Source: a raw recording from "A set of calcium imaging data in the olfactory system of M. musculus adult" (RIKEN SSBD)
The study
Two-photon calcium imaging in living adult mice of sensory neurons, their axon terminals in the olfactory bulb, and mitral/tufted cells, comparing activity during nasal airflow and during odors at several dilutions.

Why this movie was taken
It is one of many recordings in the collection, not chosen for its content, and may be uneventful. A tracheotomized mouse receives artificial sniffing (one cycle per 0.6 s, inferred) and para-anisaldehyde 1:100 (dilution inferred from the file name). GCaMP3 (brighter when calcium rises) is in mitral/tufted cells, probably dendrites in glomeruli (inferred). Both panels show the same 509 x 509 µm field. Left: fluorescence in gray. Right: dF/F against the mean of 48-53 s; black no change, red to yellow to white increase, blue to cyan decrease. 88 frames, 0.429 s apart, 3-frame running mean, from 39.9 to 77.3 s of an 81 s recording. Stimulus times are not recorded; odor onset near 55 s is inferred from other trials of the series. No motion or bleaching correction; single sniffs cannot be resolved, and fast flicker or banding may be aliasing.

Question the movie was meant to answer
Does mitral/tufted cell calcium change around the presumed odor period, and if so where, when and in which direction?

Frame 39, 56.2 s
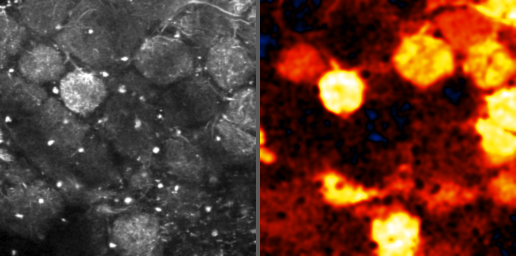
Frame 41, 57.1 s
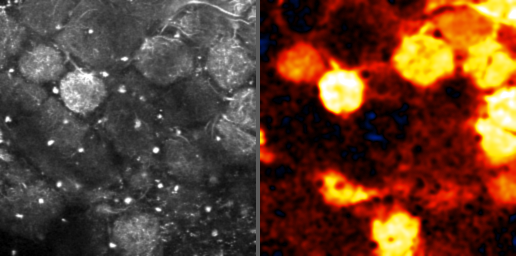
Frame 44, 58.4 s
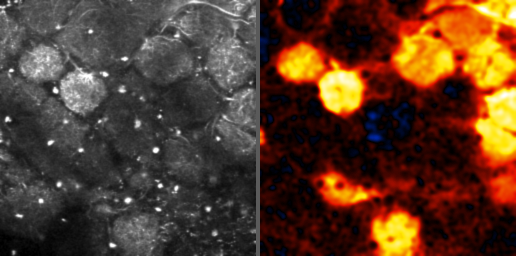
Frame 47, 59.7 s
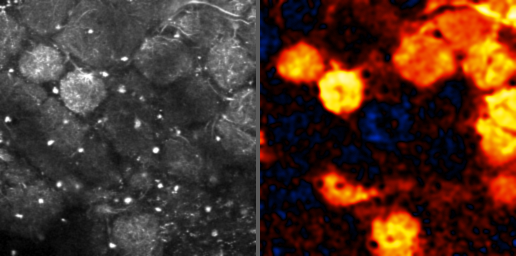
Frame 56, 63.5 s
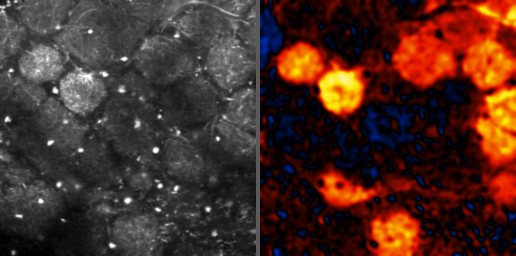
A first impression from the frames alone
A glomerulus that starts late also stops late, as if it follows a delayed stimulus such as an odor metabolite. Seen: its tufts are barely raised at 55.8 s, fill in at 56.2 s, peak near 58.4 s while the strongest responder is falling, and stay bright through the 67.4-68.7 s collapse. They fade largely by 73.0 s and fire again at 73.9 s. Line-scan order cannot explain this, because it lies at nearly the same scan height as the moderate responders. Established: a simple high-affinity receptor should start early and end late, and nasal mucus enzymes can convert aldehydes. Inference: late start plus late end fits a slowly formed product (alcohol or acid), slow access to one epithelial zone, or slow receptor kinetics better than high affinity. A recurrent circuit with slow build-up is also possible.

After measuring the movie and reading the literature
One glomerulus responds to odor sluggishly and outlasts it
In three of three repeats of one odor in one mouse, a single small unit of the smell center switches on about half a second later than eight neighbors and fades seconds after them, so what drives it builds up and dies away slowly; these movies cannot show whether that is an odor breakdown product, a slow receptor or the local circuit.

Nothing here tests the cause. There are no images of the sensory terminals, no enzyme block, no candidate product, no dilution series and no record of the odor waveform. What can be tested is the timing, in one animal and one field.

Para-anisaldehyde activates eight measured regions almost together. One glomerulus beside the strongest responder differs in 3 of 3 trials. It reaches half-height 0.5-0.8 s late, while the others spread by only about 0.1 s, and falls to half 1.4-2.5 s late. Over 68.7-70.4 s it holds 0.30-0.40 dF/F, when the eight lie between -0.15 and +0.13. Drift, saturation, spill-over and scan order do not explain it. The three-frame averaging acts on every region alike, so it cannot create the difference.

The reader proposed a delayed stimulus. The trace is better called slow: smoothing the other responders fits better than shifting them, in each trial and on each edge separately. One time constant near 2.3 s describes the trial mean well (R2 0.97), and the other eight need 0.27 s or less. But the edges disagree: 1.3-1.9 s for the rise, 3.0-3.9 s for the fall. Simple accumulation is therefore an approximation.

The eight early responders also carry the artificial sniff, aliased to 0.66 Hz. Its phase advances 1.02-1.04 degrees per scan row, against 1.007 predicted for a 0.6 s sniff. The late glomerulus shows none of the ripple in the expected phase. A ripple of its neighbors' typical relative size would have been recovered; one about half that size might be missed. Its sniff following is reduced, not shown to be absent.

Late persistence is not unique: three other places keep a tail in all trials, including a top-left region that jumps as the others collapse. Slow indicator clearance is disfavored by fast tail drops in 2 of 3 trials; the third does not help. The "re-firing" at 73.9 s is an irregular bump that falls at other times in other trials.

A simple high-affinity receptor should start early, as the reader argued, and is disfavored. A metabolite remains possible, since a preprint reports delayed, weakly sniff-modulated responses to nasal metabolites of esters and aldehydes, but with shifts of 50-200 ms. Slow receptor kinetics, retained odor and persistent circuit firing fit at least as well.

The nearest paper opened, PMC8059884, already describes slow rises, slow returns after offset and tonic responses without respiratory coupling in mitral/tufted glutamate input. What is left as new is this odor, this glomerulus and its time constants. The source paper was not found and may plot these traces. Imaging this glomerulus's terminals, then applying p-anisyl alcohol and p-anisic acid, would separate the explanations.

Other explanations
1. Odor metabolite. For: late, weakly sniff-modulated responses are reported for nasal metabolites of esters and aldehydes; human enzymes convert aromatic aldehydes in vitro. Against: reported latency shifts are about 50-200 ms versus 0.5-0.8 s here; no product or block tested. 0.16.
2. Slow receptor/transduction or odor retained locally. For: smoothing with a fall slower than the rise. Against: no terminal images. 0.33.
3. Slow circuit excitation or persistent firing. For: fall slower than rise; irregular trial-specific bumps. Against: onset is slow too. 0.24.
4. Lateral inhibition then release. For: top-left region jumps to 0.18-0.25 as the others collapse. Against, for this glomerulus: the one form fitted gave a negative inhibition term and R2 0.94; other forms were not tried. 0.10.
5. High-affinity receptor with slow clearance. For: slower fall. Against: predicts early start; R2 0.92. 0.06.
6. Slow indicator through high expression. For: highest resting brightness (0.29), and the top-left region with a tail is also bright (0.25). Against: neighbor at 0.23 is fast; in 2 of 3 trials a tail drop (-0.12, -0.15) is 3-4 times what tau 2.3 s allows and 5-7 SD of baseline frame differences. In the third it is not (-0.10 against -0.08). 0.05.
7. Imaging or processing artefact: not an explanation of the difference; under 0.02, outside the split.

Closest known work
Nearest: PMC8059884 (passages opened), glutamate input to mitral/tufted tufts. Same: for one odorant, glomeruli differ, with slow "facilitating" rises, prolonged increases returning slowly after offset, and tonic signals without respiratory coupling, consistent over repeats. Left as new: this odor and glomerulus, and the measured time constants in mitral/tufted calcium.
PMC13684750 (preprint, passages opened): metabolites of esters and aldehydes drive delayed, weakly inhalation-modulated glomerular and mitral/tufted responses. Differs: lags of tens to hundreds of ms, identified glomeruli, acids applied directly, awake mice.
PMC6768483 (passages opened): region- and odor-dependent rise times in receptor-neuron glomeruli; no late-offset pairing seen in the passages read.
PMC10039900 (passages opened): human ALDH/AKR convert aromatic aldehydes in vitro; p-anisaldehyde not found in the passages.
PMC3610170 (passages opened): no matching late glomerulus in the passages.
Not readable: PMC6674558. Patterson et al. 2013 on odor afterimages and Matsumoto et al. 2009 on persistent mitral discharge were seen only as citations.

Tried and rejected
Scan order (line time added, lag remains); drift, saturation, copied trials; spill-over (quadrants agree). Three-frame averaging blurs every region alike over about 1.3 s, so it cannot make one region lag, but it hides true latency and shrinks sniff ripple. dF/F display scaling was avoided by using the gray panel; the unsubtracted offset changes amplitude, not timing. Pure delay. Weak amplitude as cause: a weaker responder (0.76) lags the mean by about 0.2 s only in main. First ripple correlation ignored row phase; replaced by checks. My earlier wording that one time constant accounts for everything, and that the ripple is absent, did not survive a check and is narrowed.

